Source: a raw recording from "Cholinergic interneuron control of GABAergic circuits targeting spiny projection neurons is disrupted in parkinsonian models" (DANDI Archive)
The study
The authors ask how striatal cholinergic interneurons, which release acetylcholine, act on GABAergic interneurons that regulate spiny projection neurons, comparing healthy mice with mouse models of Parkinson's disease.

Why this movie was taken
It is one of many repeated trials imaging electrically evoked acetylcholine release in control and Parkinson's-model slices; it was not chosen for what it shows. This is a control male C57BL/6 mouse (mouse 2, slice 1, field 2, trial 3), striatum in a live 280 µm sagittal slice, two-photon excitation at 920 nm. GRAB-ACh3.0 is a membrane sensor that brightens when it binds extracellular acetylcholine. Left panel: fluorescence, fixed contrast. Right panel: dF/F against the 3 s before the pulse, -20% (black) to +150% (white), more heavily smoothed. A single electrical pulse from a bipolar electrode outside the field is logged at 4.95 s. The clip runs 0 to 8.991 s, 176 frames, about 51 ms apart. The field is a 50 µm disc; black corners and central dot are unscanned. Frames are smoothed over 3 time points, which blurs timing slightly; fine flicker is photon noise; motion and bleaching are uncorrected. No structures are labelled. Any drug in the bath is not stated in the text given.

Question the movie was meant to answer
Does the sensor's fluorescence change around a single electrical pulse in control striatum and, if so, when, where and for how long?

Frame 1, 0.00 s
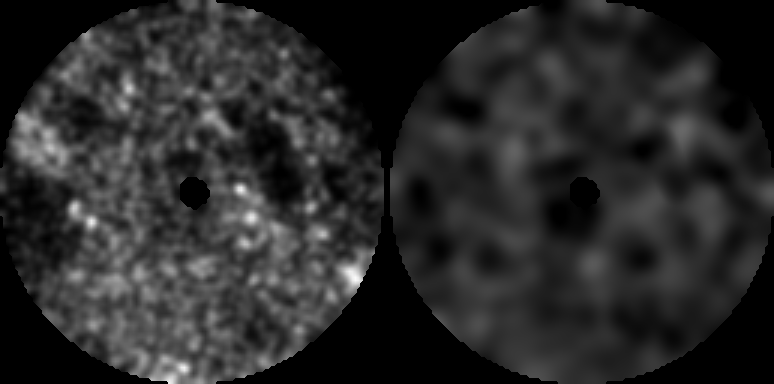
The striatal neuropil is at rest here, about five seconds before the pulse, with no sign of coordinated acetylcholine release. Cholinergic interneurons make up only about 1-2% of striatal neurons [PMC5670143], but in other work their axons form a dense, beaded plexus through the tissue. Many fire spontaneously in slices, so some acetylcholine probably leaks out continuously. Modelling of striatum suggests that diffusion thins each quantum first, because acetylcholinesterase there is fairly sparse, while the enzyme keeps the ambient level low [PMC8878708]. GRAB-ACh3.0, built on a muscarinic M3 receptor, sits in cell membranes and reports the transmitter that reaches it outside the cell.

The sensor-bearing membranes form a fine-grained mesh across the field, probably packed dendrites, axons and perhaps glial processes. The mesh is interrupted by dim patches several micrometres across, which could be cell bodies, vessels or myelinated fibre bundles that carry little surface sensor. Brighter spots mark denser membrane or expression, not necessarily release sites.

In dF/F the tissue stays near its baseline, with weak, scattered patches that smoothed photon noise can explain; one frame cannot separate these from spontaneous release. The pulse should excite cholinergic axons together, testing how much transmitter they release, how widely it spreads and how quickly the signal clears, although the sensor's own unbinding also shapes that decay.

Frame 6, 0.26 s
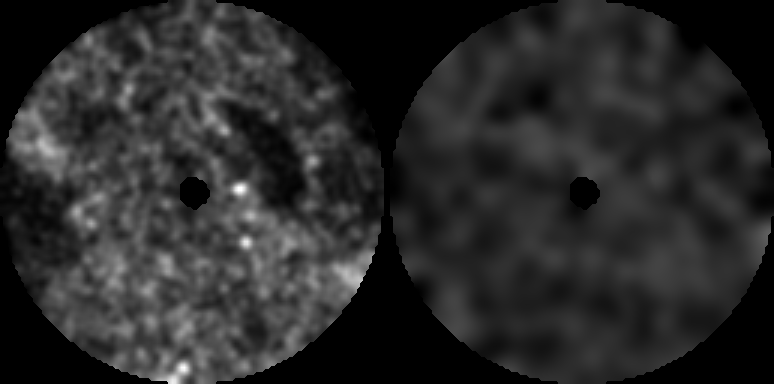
The striatal tissue stays at rest over this quarter second, with no coordinated acetylcholine release. The weak dF/F patches appear, shift and fade within a frame or two instead of growing from a fixed site. That argues against release events large enough to detect: in other work GRAB-ACh3.0 takes hundreds of milliseconds to lose its signal after acetylcholine falls, so a real event should stay in place over several of these frames. Photon noise is the better explanation.

Cholinergic axons may still be firing. If they fire out of step, each would add only a little transmitter, which acetylcholinesterase would quickly remove, leaving a steady or undetectable background.

The elongated dim patch beside the central neuropil keeps its place and outline, which supports a real structure with little sensor, such as a cell body, vessel or fibre bundle. The bright spot next to it also persists, so it probably marks dense sensor-bearing membrane, not a burst of release.

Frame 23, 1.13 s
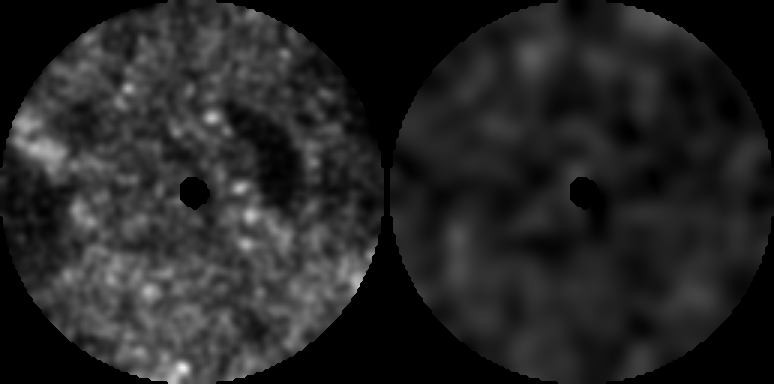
The striatal tissue shows no coordinated acetylcholine release, but one local signal is too persistent to dismiss as flicker. At the outer border of the elongated dim structure, a patch about 3 µm wide rises to roughly 25% dF/F between 0.26 and 0.41 s, holds that level until 0.77 s, then drops and is gone by about 1.1 s. The sensor fluorescence itself brightens there by about 40% over the patch's usual level, while the ring of tissue around it stays level.

Photon noise smoothed over three frames should not hold a patch for eight. Spontaneous release is possible: a single cholinergic interneuron can evoke a GRAB-ACh3.0 signal in a slice [PMC10611775]. However, a flat plateau that ends within a few frames would need repeated release, because one burst should fade steadily. A small piece of bright membrane moving or changing focus at that border could do the same, although the tissue around it does not shift. I would call it a candidate, not an event.

The whole neuropil also dims by about 5% over the first second, which fast early bleaching explains without any fall in ambient acetylcholine.

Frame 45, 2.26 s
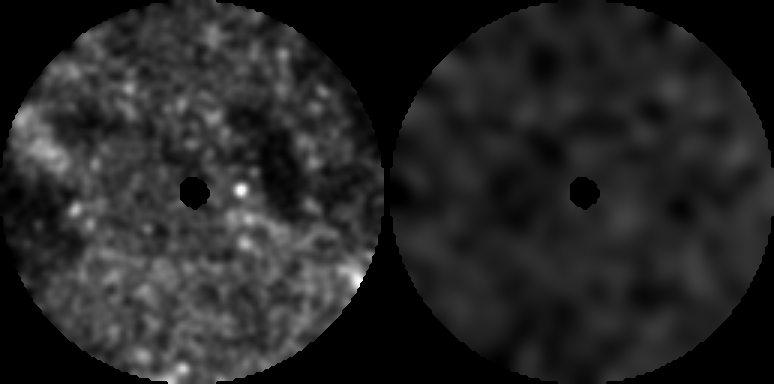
The striatal tissue remains at rest, and nothing in this stretch amounts to detectable acetylcholine release. The patch that held at the outer border of the dim structure for about 0.4 s does not return as a stable signal, so if it was release it was not a steady source. A weak dF/F rise lies across that structure at 1.90 s but has broken up by 2.06 s, within the few frames over which smoothing spreads a single fluctuation; photon noise explains it better.

The compact bright spot beside the central neuropil stays in one place while its brightness flickers, and no lasting dF/F rise accompanies it. Dense sensor-bearing membrane explains it better than an active varicosity.

From about 1.95 s the tissue is inside the window that defines its own baseline, so dF/F near zero is partly built in. It excludes large transients here, but says nothing about the absolute level of ambient acetylcholine or whether cholinergic axons are firing.

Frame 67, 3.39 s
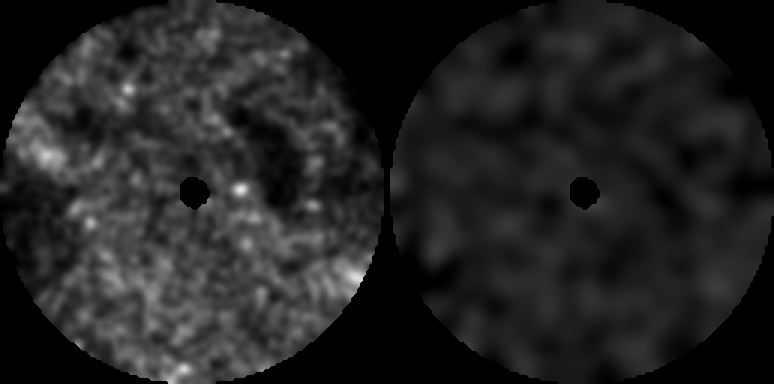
The striatal tissue is still at rest, with no detectable coordinated acetylcholine release about 1.5 s before the pulse. The broadest weak dF/F rise builds from about 3.03 s to roughly 20% at 3.19 s, in neuropil on the far side of the field centre from the elongated dim structure. Sparse sensor is a poor excuse there, so a small spontaneous release is worth considering. However, it is gone by 3.29 s, with no fading tail, and its average over those frames is no larger than dips and rises elsewhere before the pulse.

Elsewhere, dips come and go alongside the weak rises, some of them in or beside the dim structure. Brief release should only brighten the sensor, so this two-way flicker favours photon noise. The dim structure and the compact bright spot hold their places, so the tissue has not shifted appreciably. Scattered cholinergic firing below this detection limit remains possible.

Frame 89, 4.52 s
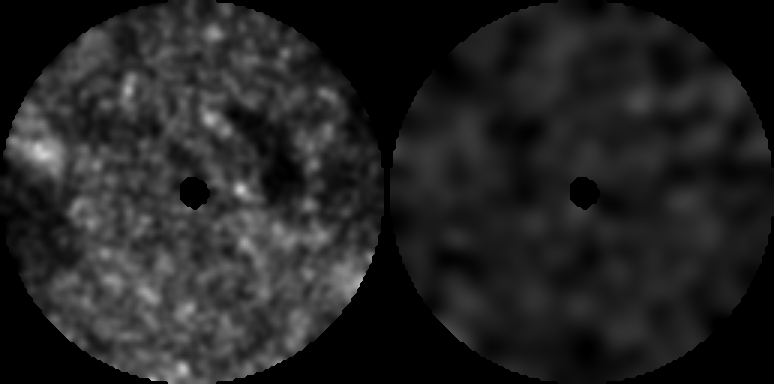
The striatal tissue stays at rest up to about 0.4 s before the pulse, with no detectable coordinated acetylcholine release. The clearest local feature is a small dF/F dip in neuropil near the field centre, on the side away from the elongated dim structure. It appears at 3.60 s, is still there slightly displaced at 3.75 s, and is gone by 3.96 s, with weaker dips nearby at 4.16 and 4.52 s.

A fall in ambient acetylcholine could in principle dim GRAB-ACh3.0, but a shared pause in cholinergic firing should dim the sensor across much of the neuropil, not one patch a few micrometres wide. Photon noise over locally sparse sensor is more likely.

Weak rises elsewhere also fail to hold their places, including one beyond the dim structure at 4.52 s. The main structures keep their positions, so a pulse response would have to stand out as a larger, longer-lasting rise than this flicker.

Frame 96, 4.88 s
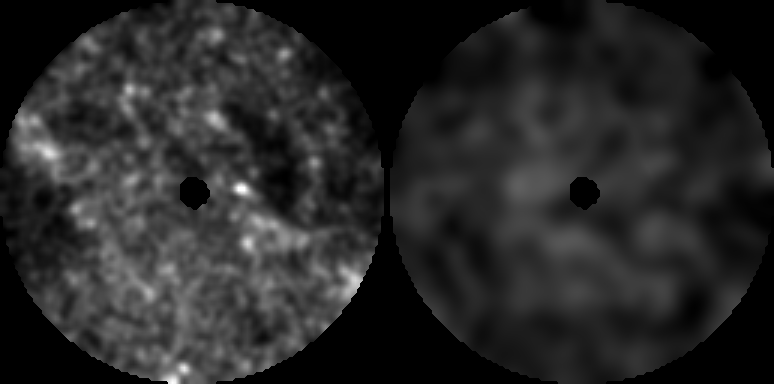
The sensor signal is beginning to rise across much of the neuropil, probably the first trace of evoked acetylcholine release. Until 4.83 s the tissue shows only small, shifting dF/F patches. At 4.88 s a weak rise appears in several places at once, strongest around the field centre and through the neuropil on the side away from the elongated dim structure, while much of the outer rim stays near baseline. It is broader than the earlier flicker.

This does not show that release came before the pulse logged at 4.95 s. Three-point smoothing mixes in the next frame, whose scan may overlap the pulse, so the signal can leak backward. The central bias could reflect when each part of the disc was scanned, not where axons released first. A spontaneous event or noise cannot be excluded from one frame; true release should strengthen and persist over the next frames, because many cholinergic axons would be excited together.

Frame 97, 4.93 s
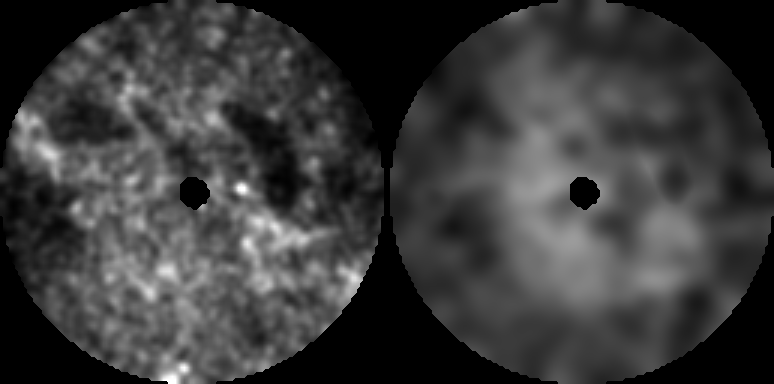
Acetylcholine release is now very probably under way across the striatal neuropil. The broad dF/F rise of 4.88 s has strengthened over about 50 ms instead of breaking up, averaging about 29% over the field and reaching 65-85% in its brightest parts. Fluorescence brightens too, especially in the neuropil on the side away from the elongated dim structure, far more widely than the earlier flicker. This supports the evoked-release reading and makes noise unlikely.

The pulse probably fires many cholinergic axons together, so calcium entry at their varicosities releases acetylcholine faster than diffusion and acetylcholinesterase can remove it. The rise is about 50% in the inner half of the field but only 12-15% near the rim. This need not be transmitter spreading outward: other control fields recorded the same way lag at the rim too, so the order in which the disc is scanned probably explains it. The compact bright spot does not brighten clearly. Responsive surface sensor should, so this begins to count against dense sensor-bearing membrane. Smoothing across frames still prevents reading a true onset before 4.95 s.

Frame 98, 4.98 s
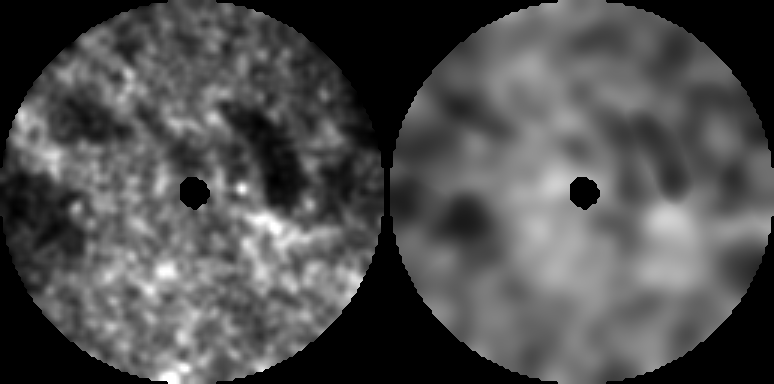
Acetylcholine is now reaching sensor across nearly the whole striatal field. GRAB-ACh3.0 brightens further in the first frame labelled after the pulse, to about 54% dF/F on average: roughly 35-65% through much of the neuropil, above 80% in about a tenth of the field, and up to 120% in a patch beside one end of the elongated dim structure. The rim, which lagged at 4.93 s, has reached about 44%, against nearly 70% around the centre. Strengthening everywhere at once fits many cholinergic varicosities releasing together, although 51 ms frames could miss fast spread.

The elongated structure, at about 20%, and a dim patch on the opposite side, at about 5-10%, stand out as weak responders. They probably hold little surface sensor, so nonresponsive background dilutes their dF/F, and the display damps dim areas further; they need not lack acetylcholine nearby. Likewise, the brightest patch could reflect denser release sites or simply more accessible sensor.

The compact bright spot still does not clearly brighten, although nearby membrane does, which weakens my reading of dense sensor-bearing membrane: internal sensor or autofluorescent material is also plausible. It sits close to the brightest level the display can show, so a small response could be hidden.

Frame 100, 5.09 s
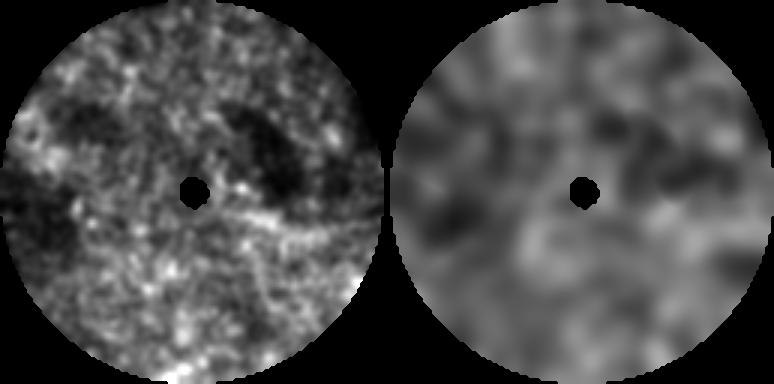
The acetylcholine signal has passed its peak and begun to fall, so release after the single pulse was probably brief. GRAB-ACh3.0 stays at its highest through 4.98 and 5.03 s, at about 54-57% dF/F on average, then drops to about 46% by 5.09 s, still well above rest. The neuropil around the centre is highest at 4.98 s and the rim at 5.03 s; scan order and frame smoothing probably explain this, as other control fields show a similar lag. A patch beside one end of the elongated dim structure and a curved strip in the neuropil opposite stay above their surroundings, near 75-90% and 60-80%.

With no further spikes driven by the electrode, free transmitter probably disperses by diffusion and is broken down by acetylcholinesterase. In other striatal slices, blocking that enzyme prolonged the GRAB-ACh3.0 signal after one pulse without changing its peak [PMC13449880]. The sensor's own unbinding also slows the fall, so it need not trace acetylcholine itself. Bleaching would not reverse a rise this quickly.

The higher patches could mark denser release or slower clearance, but their edges shift between frames, so noise remains possible. The signal fades in place, which favours clearance throughout the tissue over escape from one source.

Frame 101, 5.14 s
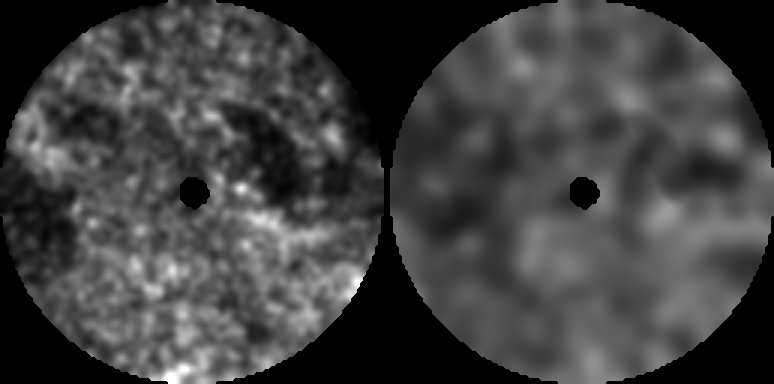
The acetylcholine signal keeps falling across the striatal neuropil, with no sign that the tissue has renewed its release. GRAB-ACh3.0 loses roughly another 10 percentage points over this 50 ms, leaving the field near 36% dF/F on average, still clearly above rest. Centre and rim now stand at the same level and fade in place, without a moving edge. Free transmitter has probably largely gone, diluted by diffusion and broken down by acetylcholinesterase, while receptors on the sensor release their acetylcholine more slowly.

The patch beside one end of the elongated dim structure remains brightest, near 65-80%, and the strip opposite falls to about 50% without moving. The patch has now lasted from 4.98 s, longer than the three-frame smoothing can carry a signal, so passing noise is less likely than I suggested at 5.09 s. It overlies a brighter-than-average band of membrane. Density alone should not raise dF/F, but a band with little unresponsive background could explain the patch as well as denser release sites. A local baseline error could also repeat in every frame.

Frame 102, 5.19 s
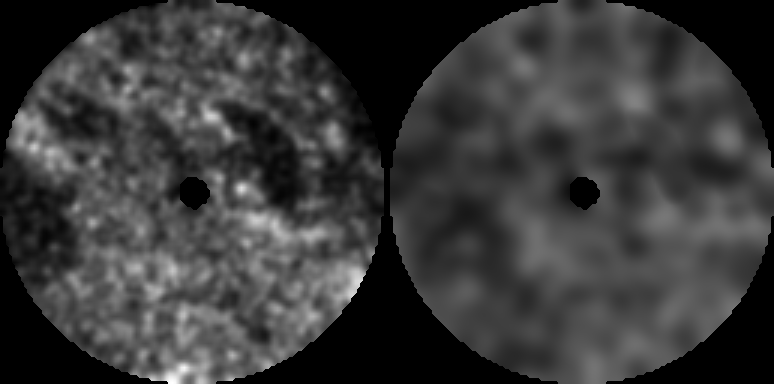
The striatal tissue is still losing its acetylcholine signal, and nothing suggests a second release. GRAB-ACh3.0 falls by roughly another 9 percentage points in 50 ms, leaving the field near 27% dF/F on average, about half its peak. The dim patch opposite is close to baseline, while the elongated structure, at about 18%, has hardly changed from its weak response.

The patch beside one end of the elongated dim structure drops to about 45-50% and stands out less from small spots beyond that structure. It, too, has lost about half of its peak, the same fraction as its surroundings, which argues against slower local clearance; denser release or more responsive sensor still fits.

The signal has halved within about 0.15 s of its peak. The sensor must therefore let go of acetylcholine at least this fast, and free transmitter must have fallen at least as quickly. Even so, a local release should remain visible for several frames here, so flickers that vanished within three frames before the pulse still fit noise better.

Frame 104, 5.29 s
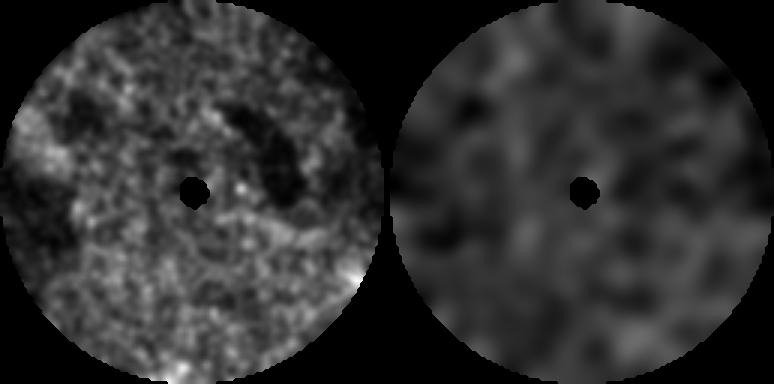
The acetylcholine signal is nearing rest across the striatal neuropil, about a third of a second after the pulse, without a second release. GRAB-ACh3.0 falls from about 27% dF/F on average to 20% at 5.24 s and 14% at 5.29 s. The absolute drop per frame is shrinking, as expected when sensor molecules shed bound acetylcholine and few rebind it because diffusion and acetylcholinesterase keep the free level low.

The patch beside one end of the elongated dim structure has merged with its surroundings at about 13-18%, and the small spots beyond it have nearly done so. This strengthens the case against a pocket of slow clearance. Some neuropil on the same side as that patch, toward the rim, still stays slightly higher, near 30%, but by little more than the flicker.

Small areas near the rim and in poorly labelled tissue are back at or just below baseline. A pause in cholinergic firing could lower ambient acetylcholine, but such scattered dips fit photon noise better.

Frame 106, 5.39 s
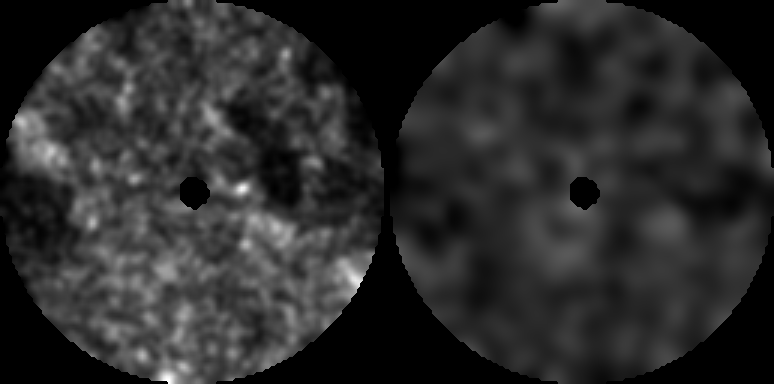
The acetylcholine signal is now close to rest across most of the striatal neuropil, less than half a second after the pulse. GRAB-ACh3.0 falls from about 14% to 11% dF/F by 5.34 s and 9% by 5.39 s, each step smaller than the last. This slowing tail suggests that the last occupied sensors are losing acetylcholine while free transmitter is low; a little continuing release cannot be excluded.

The neuropil next to the bright membrane band, beside one end of the elongated dim structure, stands a little above its surroundings again at about 20%. It coincides with the earlier strong responder, so my claim that it had merged with its surroundings may have been premature. Lingering signal there is possible, but so is noise.

The poorly labelled tissue falls slightly below baseline. The dim structure's outline also looks more broken at 5.39 s, so noise or a slight shift in tissue or focus could explain both local differences better than renewed release or a cholinergic pause.

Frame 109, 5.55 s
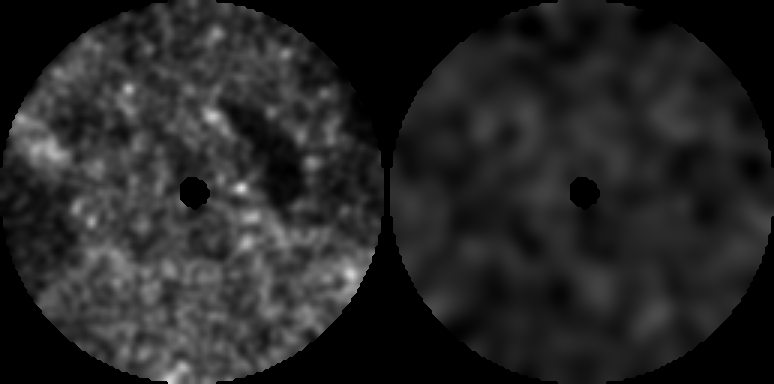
The striatal tissue has returned almost to rest about 0.6 s after the pulse, so most of this single burst of acetylcholine release has cleared. GRAB-ACh3.0 drifts down from about 9% dF/F on average at 5.39 s to 2-4% by 5.50 s and 5.55 s. Locally, what remains is no larger than the flicker before the pulse. Averaged over the field it still stands about 5% above the slow bleaching trend seen before the pulse, more than the field average usually fluctuates. Most sensor molecules have probably shed their evoked acetylcholine; the rest may be slow unbinding or a little transmitter that persists.

The patch beside the bright membrane band weakens at 5.45 s and is lost by 5.50 s, so it gives no good evidence of lingering transmitter. The elongated dim structure regains its continuous outline, so its broken look at 5.39 s was probably noise or a brief shift, not lasting movement. A new weak spot in the neuropil beyond the band, present at 5.50 and 5.55 s, could be one noise fluctuation carried over by frame smoothing; I would not call it release.

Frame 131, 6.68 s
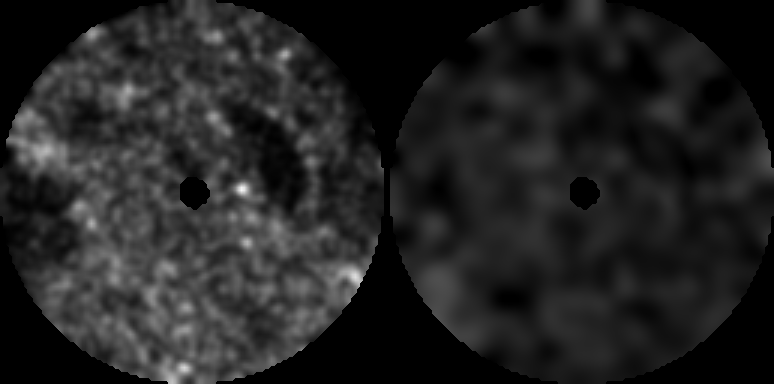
The striatal tissue settles to rest from about 0.8 to 1.7 s after the pulse, with no second wave of acetylcholine release. GRAB-ACh3.0 sits around 0% dF/F. Allowing for the sensor's steady bleaching of about 1% per second, the field average still lies 2-3% above rest until about 6.1 s and only about 1-3% by the end, so a faint slow tail of sensor unbinding or residual transmitter is possible. The weak spot beyond the bright membrane band is gone by 5.75 s, which supports noise. A rise near the rim, beside the poorly labelled tissue, appears at 5.75 s, is gone by 5.91 s and returns near there at 6.68 s. Sparse sensor and photon noise explain it better than repeated release.

In other work, cholinergic interneurons can pause after synchronous excitation, partly through intrinsic potassium currents and dopamine receptors [PMC12187130], and muscarinic autoreceptors curb their release. No shared dip below the bleaching trend appears here, but ambient acetylcholine may be too low for a pause to register. The dim structure and compact bright spot hold their places, so the return to baseline is not explained by tissue drift.

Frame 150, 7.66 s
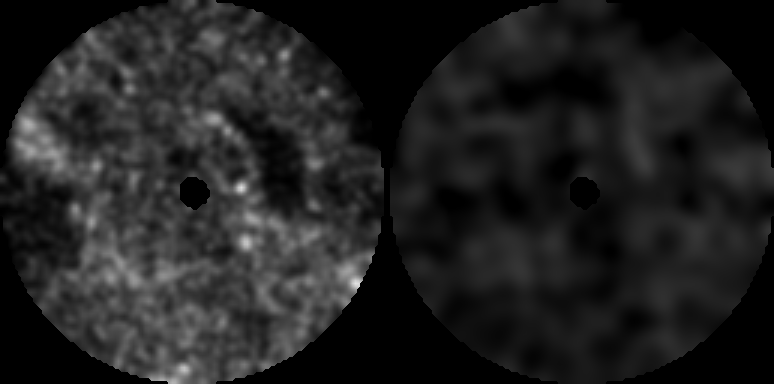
The striatal tissue remains at rest from about 1.7 to 2.7 s after the pulse, with no detectable renewed acetylcholine release. GRAB-ACh3.0 stays near 0% dF/F, with small rises and dips that change place between the frames. Cholinergic interneurons may have resumed their own firing, but unsynchronised spikes would probably add too little transmitter to register. No shared late rise marks a rebound of their firing.

A weak dF/F patch at the inner border of the elongated dim structure at 6.99 s is gone by 7.19 s, and a thin streak lies along that border at 7.66 s. Release from an axon running there is possible, but sensor level changes steeply across this border, so a tiny shift or noise is likelier. The compact bright spot also looks weaker at 6.99 and 7.66 s while holding its place, which could reflect a slight focus change or noise. Neither finding suggests prolonged release after the single pulse.

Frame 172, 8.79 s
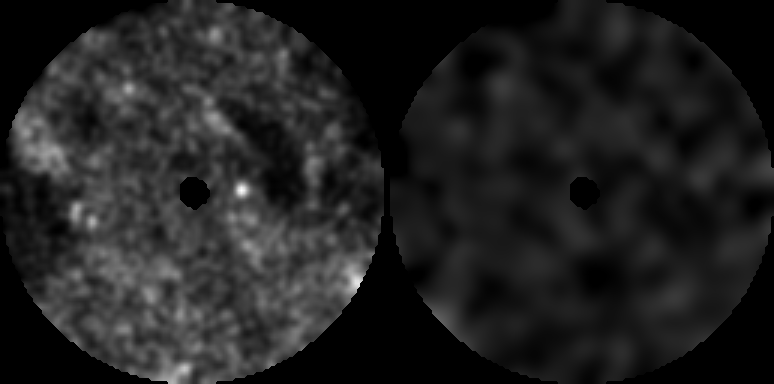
The striatal tissue stays at rest from about 2.7 to 3.8 s after the pulse, with no detectable renewed acetylcholine release. GRAB-ACh3.0 drifts to about 3-6% below its pre-pulse baseline, close to the slow bleaching seen before the pulse, so this is not evidence of a cholinergic pause. The streak along the inner border of the elongated dim structure is gone by about 7.9 s, as expected of noise or a tiny shift. A small rise beside the unscanned centre at 8.22 s is lost by 8.43 s and weakly present at 8.58 s. Repeated release there is possible, but values at the scan edge are less reliable, and the surrounding neuropil does not join in.

The compact bright spot is strong again in the same place at 8.79 s, so its earlier weakening was not a lasting loss of focus or sensor.

Cholinergic axons here thus gave one brief, widespread burst, and the signal was nearly gone within about 0.6 s. Unsynchronised firing may continue below detection, and one trial cannot show how reliably the tissue repeats this response.

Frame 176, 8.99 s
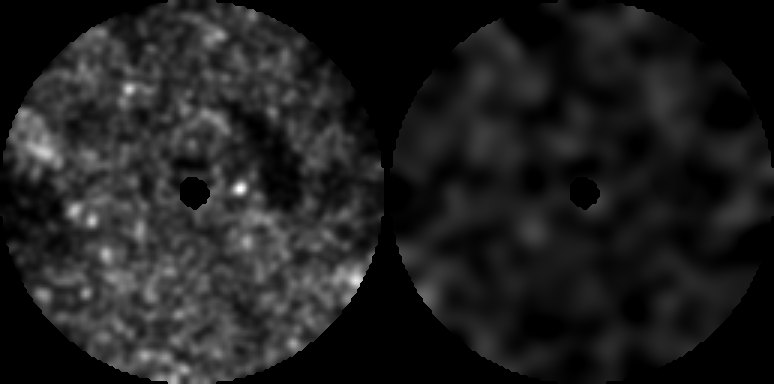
The striatal tissue ends the recording at rest, about 4 s after the pulse, with no detectable renewed acetylcholine release. GRAB-ACh3.0 averages about 4-5% below its pre-pulse baseline, where steady bleaching at the earlier rate would leave it. Rises and dips look slightly stronger at 8.99 s, but they point in both directions, and the last frame has no later neighbour to average with, so noise is the likely cause.

A dip near the rim, beyond the elongated dim structure, lasts from 8.94 to 8.99 s, while a rise persists in the neighbouring neuropil. Frame smoothing can carry noise that long, and a shared cholinergic pause should not dim one small patch. The border of the unscanned centre now shows a dip and a rise together, which weakens the case for release there at 8.22 and 8.58 s.

The dim structure and compact bright spot hold their places, so tissue drift is not hiding a lasting signal. Low-level, unsynchronised cholinergic firing remains possible.

